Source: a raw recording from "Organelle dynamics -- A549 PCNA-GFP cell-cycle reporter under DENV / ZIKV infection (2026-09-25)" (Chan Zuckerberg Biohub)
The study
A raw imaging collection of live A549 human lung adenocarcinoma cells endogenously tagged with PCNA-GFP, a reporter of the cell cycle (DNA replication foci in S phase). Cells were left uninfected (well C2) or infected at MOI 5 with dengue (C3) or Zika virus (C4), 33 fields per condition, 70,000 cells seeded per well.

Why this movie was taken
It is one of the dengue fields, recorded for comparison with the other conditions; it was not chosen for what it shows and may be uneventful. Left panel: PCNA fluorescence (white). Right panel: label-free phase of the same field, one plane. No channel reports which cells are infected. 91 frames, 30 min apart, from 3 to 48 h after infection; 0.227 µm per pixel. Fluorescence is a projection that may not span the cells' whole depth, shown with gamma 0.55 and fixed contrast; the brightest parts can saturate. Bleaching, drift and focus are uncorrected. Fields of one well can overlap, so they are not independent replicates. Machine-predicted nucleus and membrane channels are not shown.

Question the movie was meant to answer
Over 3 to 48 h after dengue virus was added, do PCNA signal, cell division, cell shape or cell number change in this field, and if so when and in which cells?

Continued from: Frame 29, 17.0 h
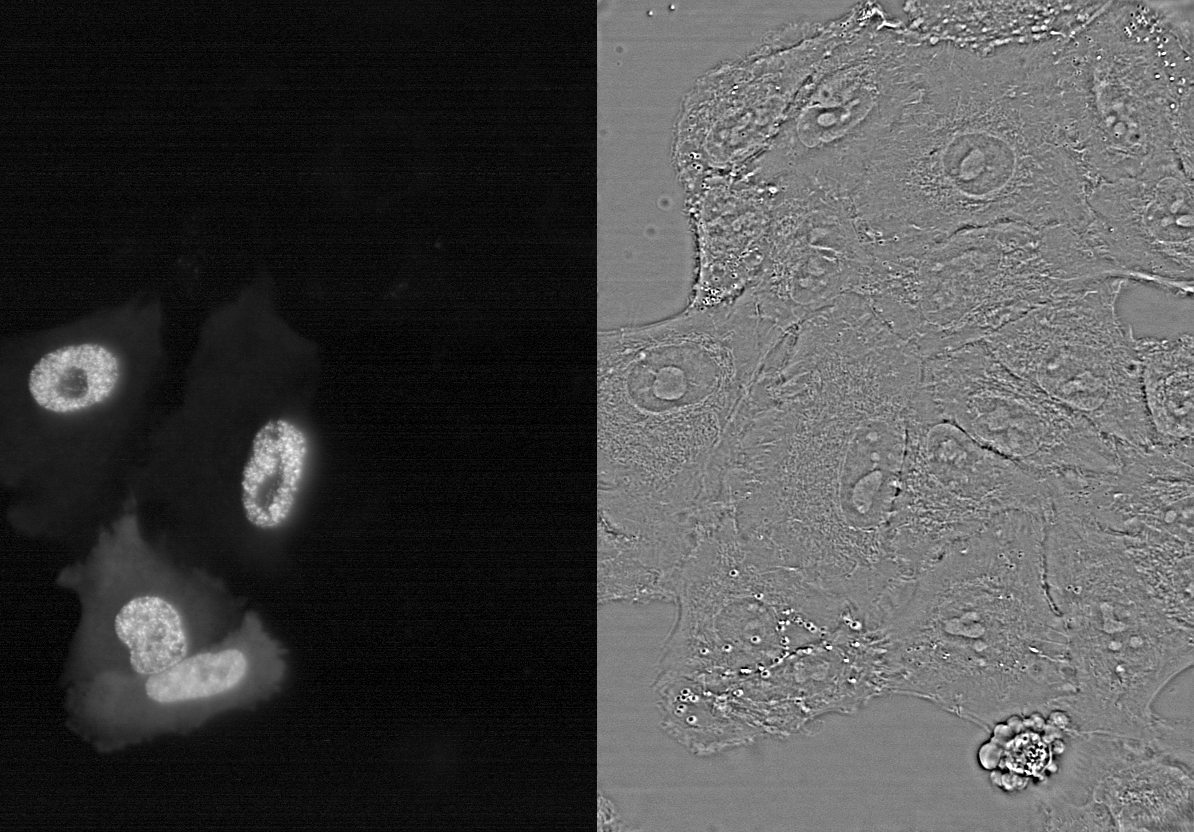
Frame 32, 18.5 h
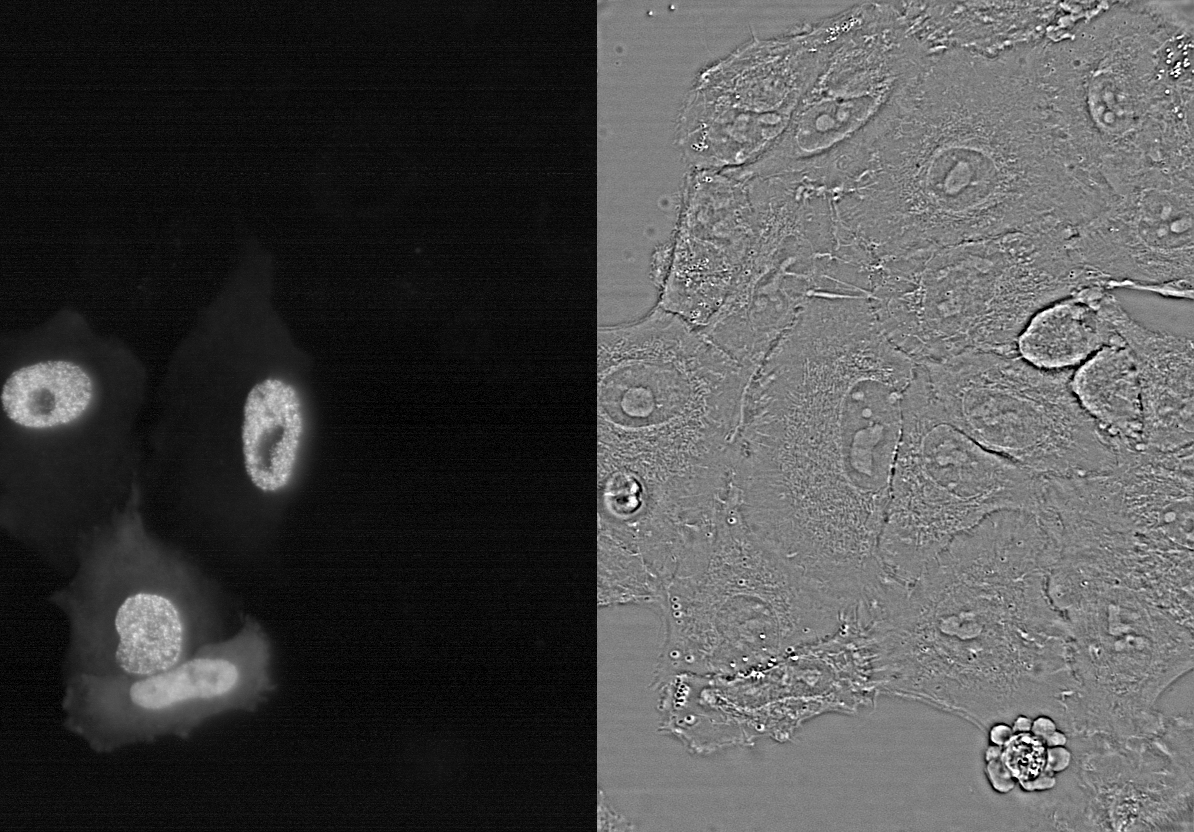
The two lower nuclei have now diverged in the replication programme. In the upper one, PCNA foci persist and by 18–18.5 h also line the nuclear rim, suggesting a move toward mid S phase, when peripheral heterochromatin is copied. The lower nucleus stays smooth around its nucleoli for the whole interval, so completed replication and G2 become more likely, though defocus could still hide fine foci. Different states, together with brighter cytoplasmic PCNA around the lower nucleus and a clearer border in phase, favour two separate cells over one binucleate cell. The other labelled pair remains in S phase, its foci becoming finer and more even.

On the patch's right side, an unlabelled flat cell contracts to a teardrop by 18 h, and two adjoining bodies lie there at 18.5 h. This is probably division, although no metaphase plate was caught. A small refractile body without PCNA appears at 18 h, perhaps a settled cell remnant. The old blebbed cell keeps large, swollen blebs. None of this is specific to dengue.

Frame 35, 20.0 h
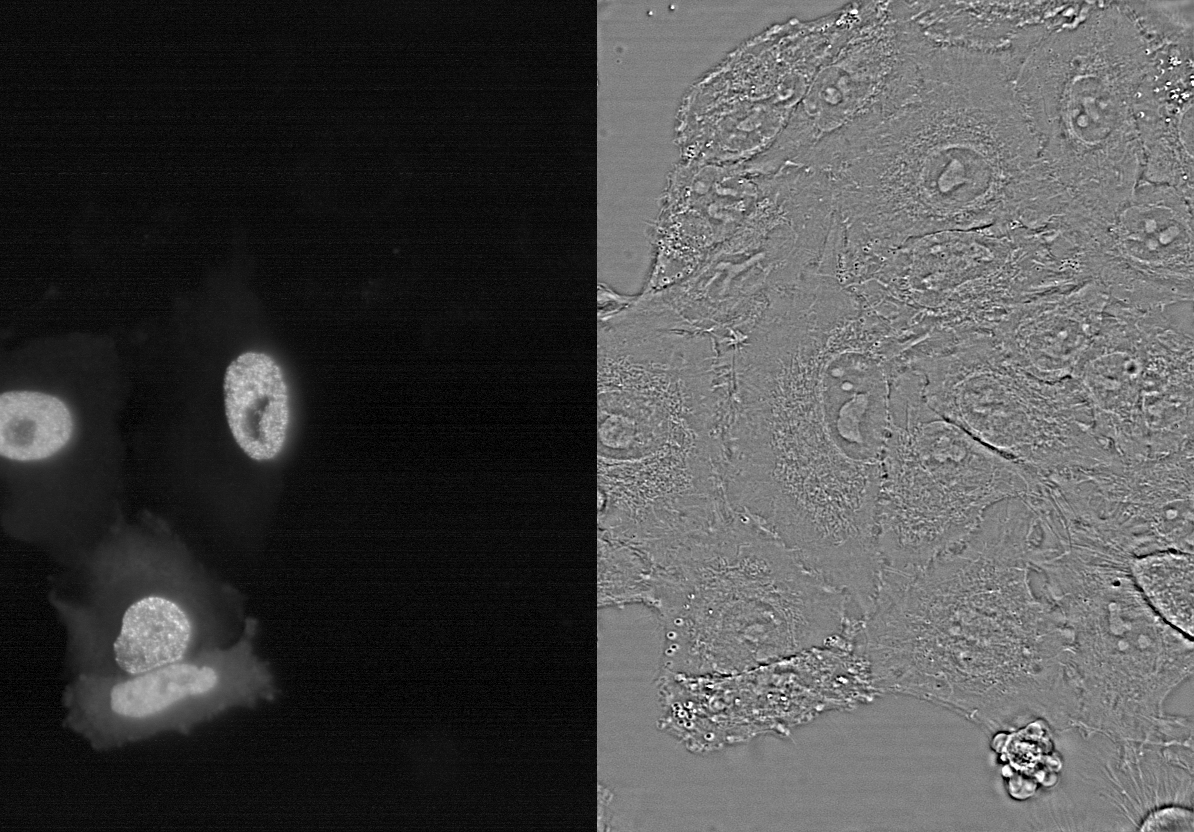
Cells on the patch's right side complete what was most likely a division: the two contracted bodies re-flatten by 19 h and by 20 h show separate, nucleolus-containing nuclei, as expected when daughters rebuild adhesions after cytokinesis. Near the lower right, two other unlabelled cells are rounded at 20 h, the lowest trailing long retraction fibres. They may be entering mitosis, but detachment would look similar.

The labelled pair begins to diverge. The right nucleus keeps sharp foci, some along its rim, while PCNA in the left one softens to fine mottling by 19.5–20 h. That could mean dispersed forks or fewer active ones, but its softer outline makes defocus a serious alternative. In the lower pair, the upper nucleus retains foci inside and at its rim, still replicating about 9.5 h after entry; the lower stays smooth, fitting G2. Phase now outlines the lower cell as a granular, probably thicker body with a sharp border, further supporting two cells. Cycling continues, with no identifiable dengue effect.

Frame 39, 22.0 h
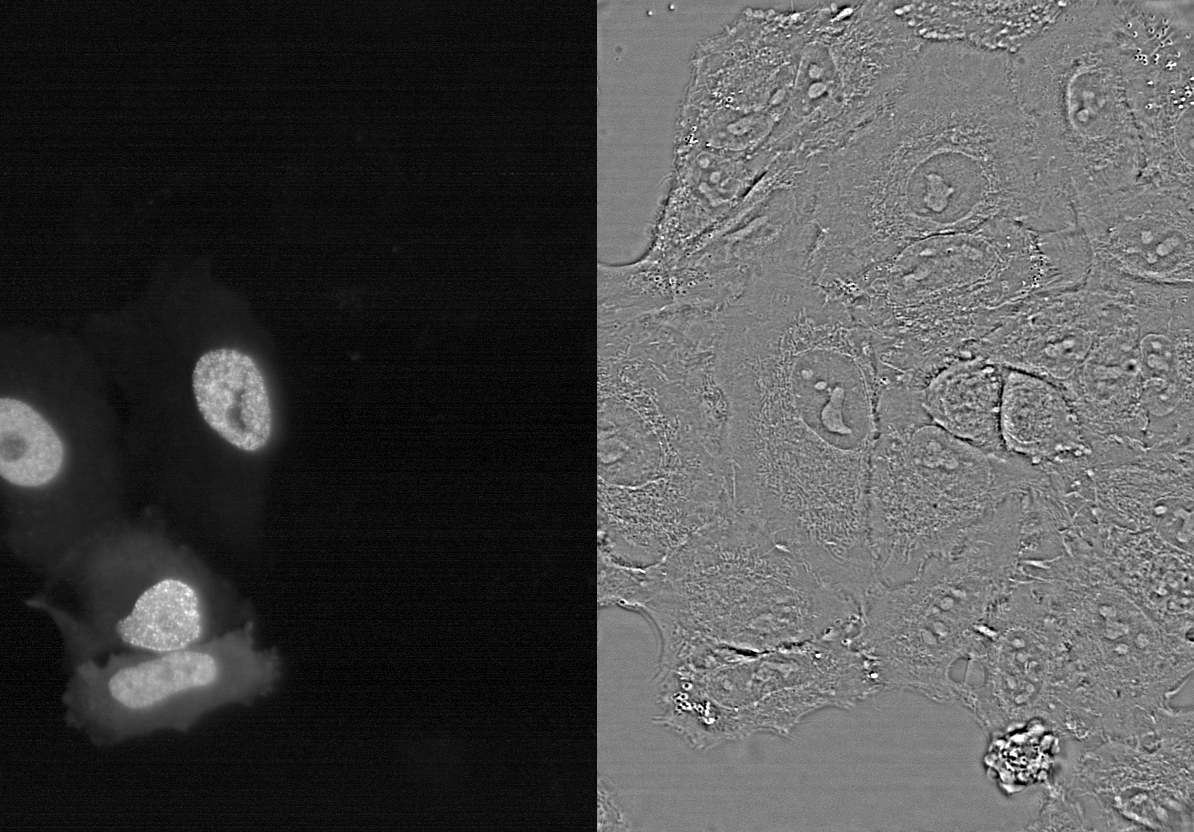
Unlabelled cells keep dividing. In mid-patch, a cell still flat at 21 h is a smooth oval held by retraction fibres at 21.5 h, with a central band suggesting a metaphase plate, and at 22 h a cleft separates two daughters. Near the lower margin, another contracts by 20.5 h, and two nuclei lie there by 21.5–22 h, so it probably divided too. Both cells noted as rounded at 20 h have re-flattened, favouring mitosis over detachment, though I cannot count their daughters.

In the lower labelled pair, the upper nucleus keeps bright PCNA foci inside and at its rim, consistent with mid S phase about 11.5 h after entry. The lower stays smooth, fitting G2, and a gap opening between their bodies strengthens the two-cell reading. The right nucleus of the other pair blurs, then regains sharp foci at 22 h, so focus fluctuates here. The left one does not regain them, so it may have left the focal part of S phase, but its softer outline means defocus could still account for this.

The old blebbed cell keeps remodelling its swollen blebs, large at 20.5–21 h and smaller at 22 h. It neither re-spreads nor breaks up, so a long-lived dying or detached cell is likely, of unknown cause.

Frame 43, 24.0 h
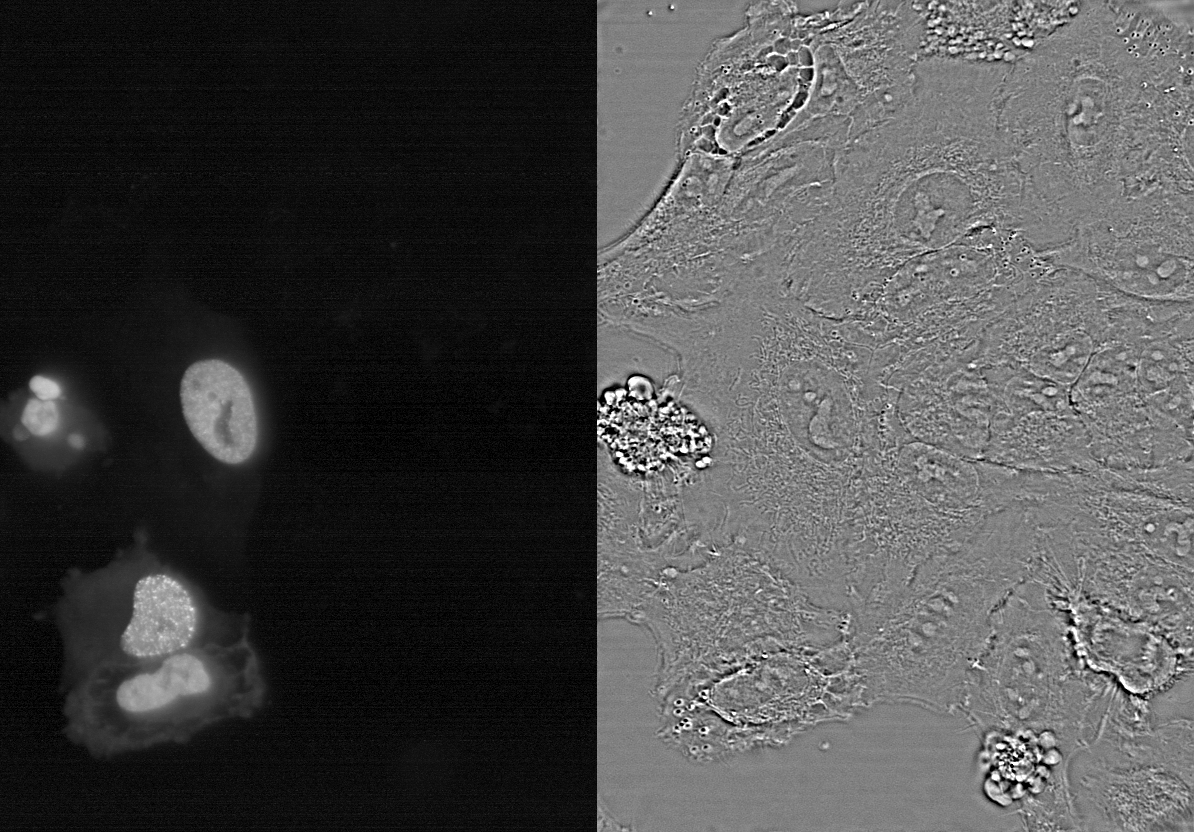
The left labelled cell dies abruptly, most likely by apoptosis. It is flat with an intact oval nucleus at 23 h. By 23.5 h it has contracted into a blebbing mass around a shrunken, lumpy nucleus, and by 24 h PCNA lies in several separate compact bodies. Nuclear fragmentation with cortical blebbing fits caspase-driven demolition better than mitosis, in which PCNA would disperse through the cell. This is the first clear death of a labelled cell, after it had entered S phase. Dengue could be responsible, but so could replication stress or background death.

Its former partner survives; its foci fade by 23 h into near-smooth PCNA while its outline stays sharp, consistent with late S or G2 about 8.5 h after entry. The upper nucleus below still replicates with bright foci. The lower cell's nucleus stays smooth while its periphery thins into strands, suggesting retraction.

Division continues alongside: the mid-patch daughters flatten, and at the patch's upper edge a cell rounded on retraction fibres at 23 h forms two joined bodies at 23.5 h and re-spreads with a knobbly surface by 24 h, probably a mitosis. An unlabelled cell at lower right contracts on retraction fibres. Another, near the upper left, develops vacuole-like gaps around its body, perhaps stress or detachment.

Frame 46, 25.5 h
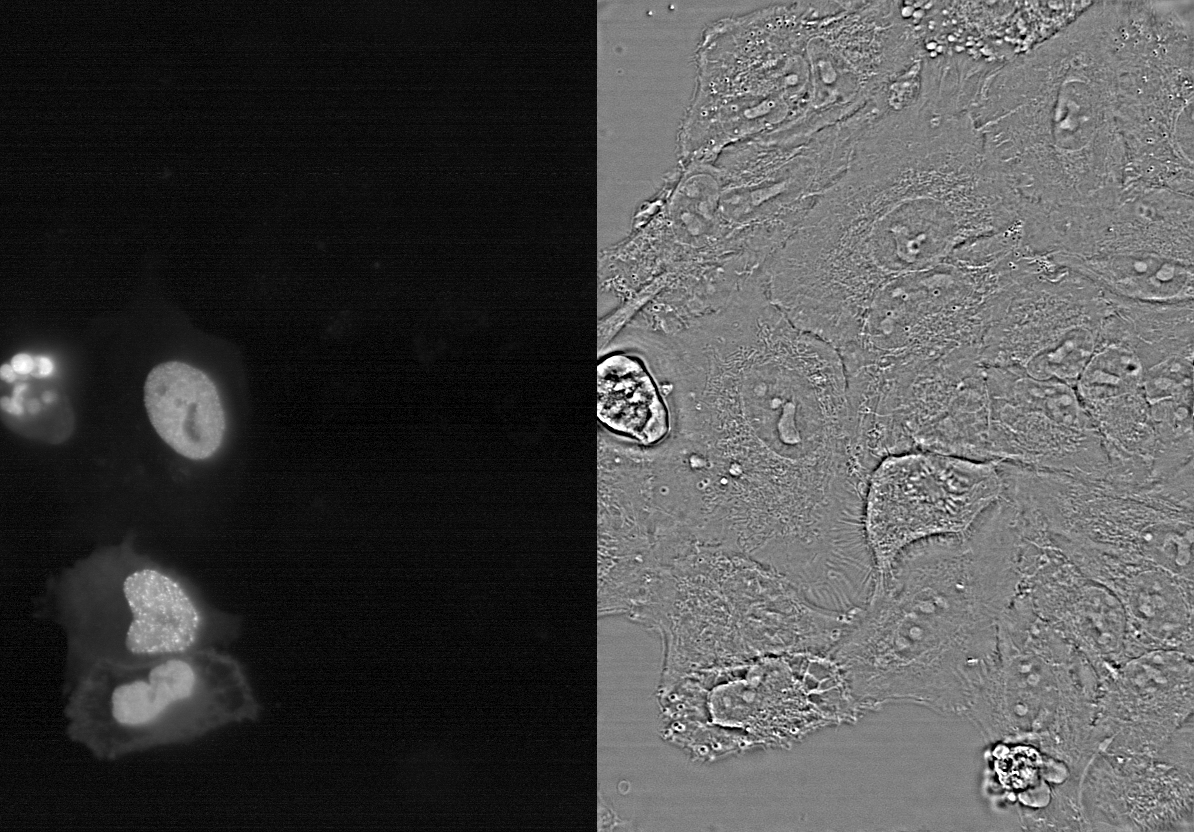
The dying labelled cell continues apoptotic disassembly. Its nuclear PCNA breaks into more bodies, some hollow by 24.5 h, probably as chromatin condenses and the clamp redistributes. Vigorous blebbing gives way by 25.5 h to a compact, smooth-edged remnant. It still holds faint PCNA outside the nuclear fragments, arguing against complete membrane rupture. The surviving partner's nucleus moves toward the vacated side, suggesting migration, and its fine PCNA speckles leave late S phase more open than I implied.

The upper nucleus of the lower pair still replicates about 15 h after entry, a long S phase. Its notch deepens, while its neighbour stays smooth and folded, with gaps around its cell body suggesting contraction.

The contracted lower-right cell flattens by 24.5 h; closely placed nuclei there later fit division without proving it. A mid-patch cell contracts between 25 and 25.5 h, perhaps entering mitosis. The upper-left cell's gaps close by 25.5 h, so its retraction was reversible rather than progressive detachment. Infection remains unassigned.

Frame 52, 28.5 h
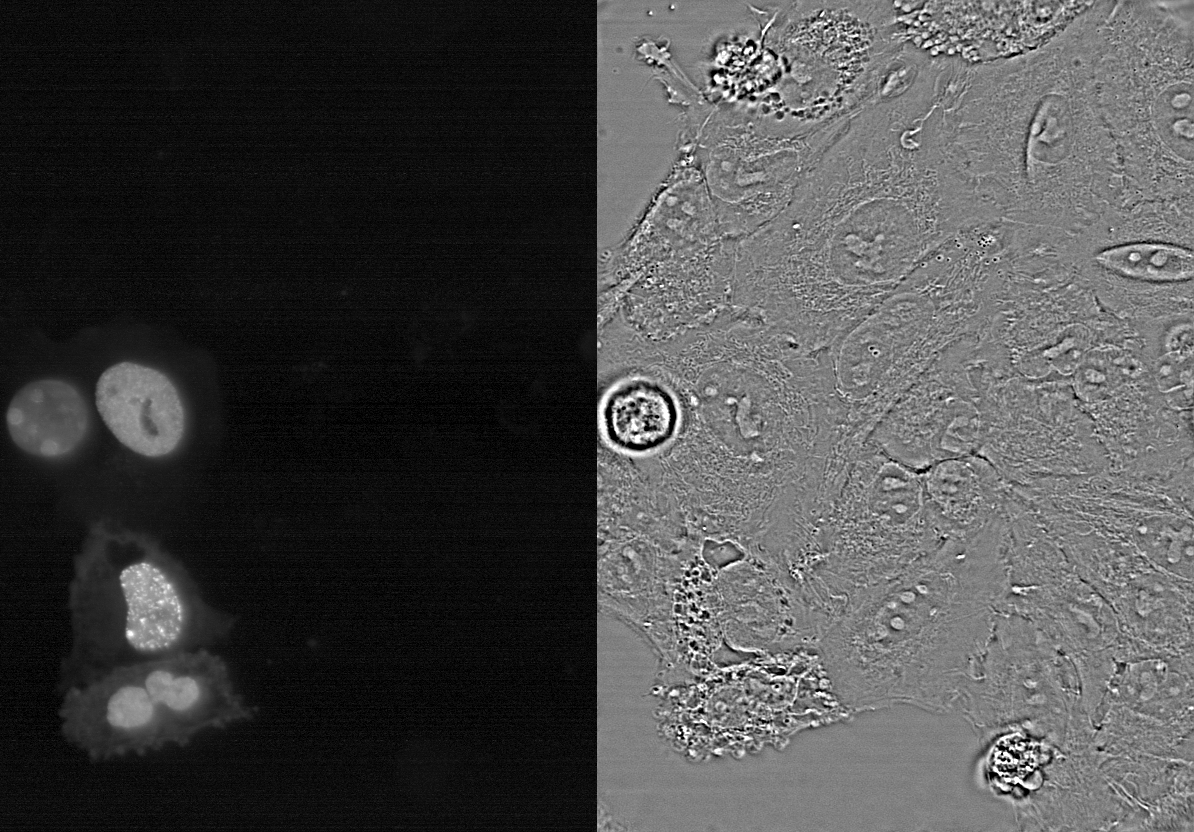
Stress and death now spread to more cells while division continues. An unlabelled upper-left cell, flat at 27 h, collapses by 27.5 h into a blebbing mass with retraction fibres, probably apoptosis. By 28.5 h its neighbour has a dense ring of vesicles around its nucleus. The upper cell of the lower labelled pair also vacuolates from 28 h, and a large void excludes cytoplasmic PCNA. Its nucleus narrows and its foci grow coarser and brighter, fitting mid-to-late S or stalled forks, about 17.5 h after entry. Virus-induced membrane stress is plausible, but infection is unassigned.

The lower cell's smooth nucleus constricts into lobes, appearing nearly divided by 28.5 h. PCNA stays nuclear and the cell never rounds, so this is deformation or fragmentation, not normal mitosis.

The apoptotic labelled cell becomes a sphere, its bright nuclear bodies fading into diffuse PCNA with a few inclusions, suggesting chromatin breakdown while the membrane still retains protein. Its surviving partner stays near-smooth. The contracted mid-patch cell splits by 26 h, and its daughters re-flatten, confirming mitosis.

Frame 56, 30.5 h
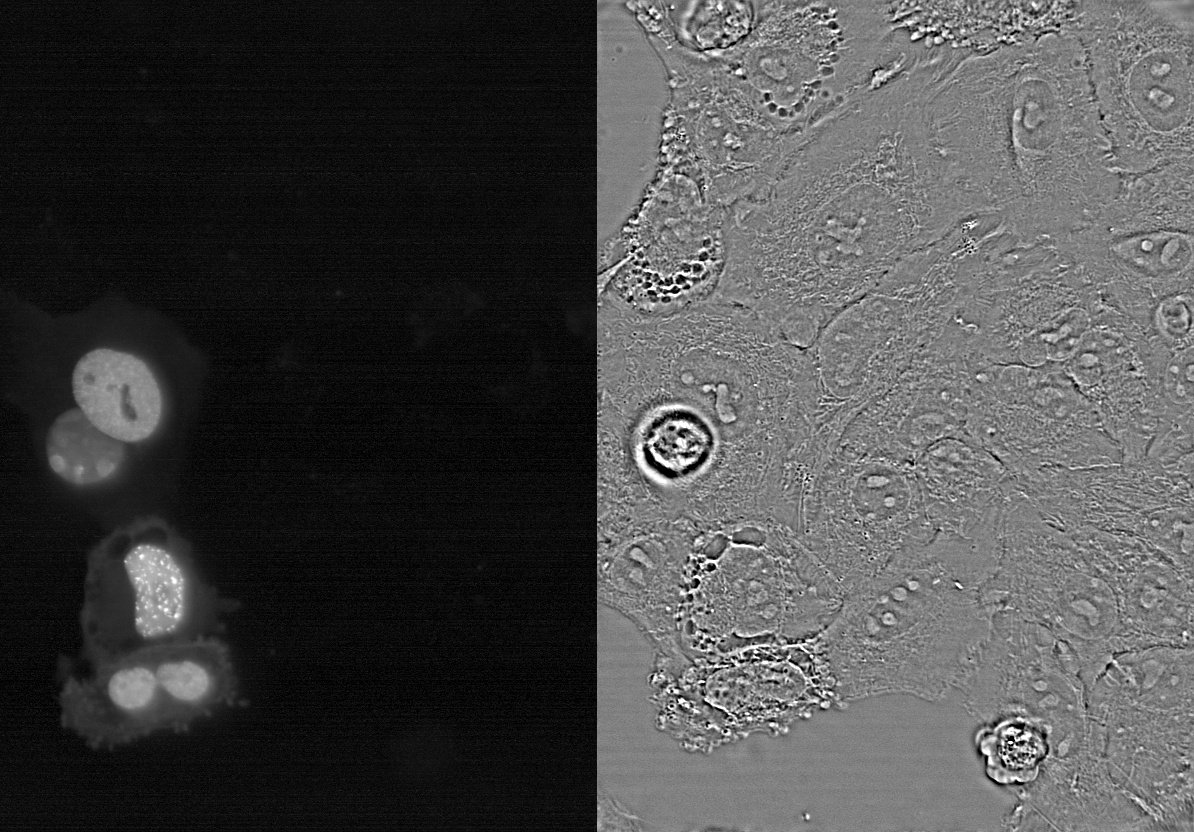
Vacuolation spreads to a third cell. At the upper-left patch edge, an unlabelled cell builds a crescent of vesicles beside its nucleus from 29.5 h, large by 30.5 h. Its vacuolated neighbour survives, while the adjacent collapsed cell stops blebbing and compacts, supporting death. Swollen ER or endosomal compartments could produce such vesicles; dengue remodels ER, but general stress would look similar and infection is unassigned.

In the upper cell of the lower labelled pair, PCNA foci remain coarse and bright inside and along the rim, about 20 h after S-phase entry. That makes slowed or stalled replication more likely. The large void also persists. Below, the small middle lobe of the other nucleus merges into the right lobe, leaving two rounded lobes joined by a narrow neck: continued nuclear deformation without rounding or PCNA dispersal.

The apoptotic sphere shifts against the survivor's nucleus, apparently overlying its cell, perhaps adhering or being engulfed. It still retains PCNA. The survivor's nucleus stays finely speckled, and no clear division occurs.

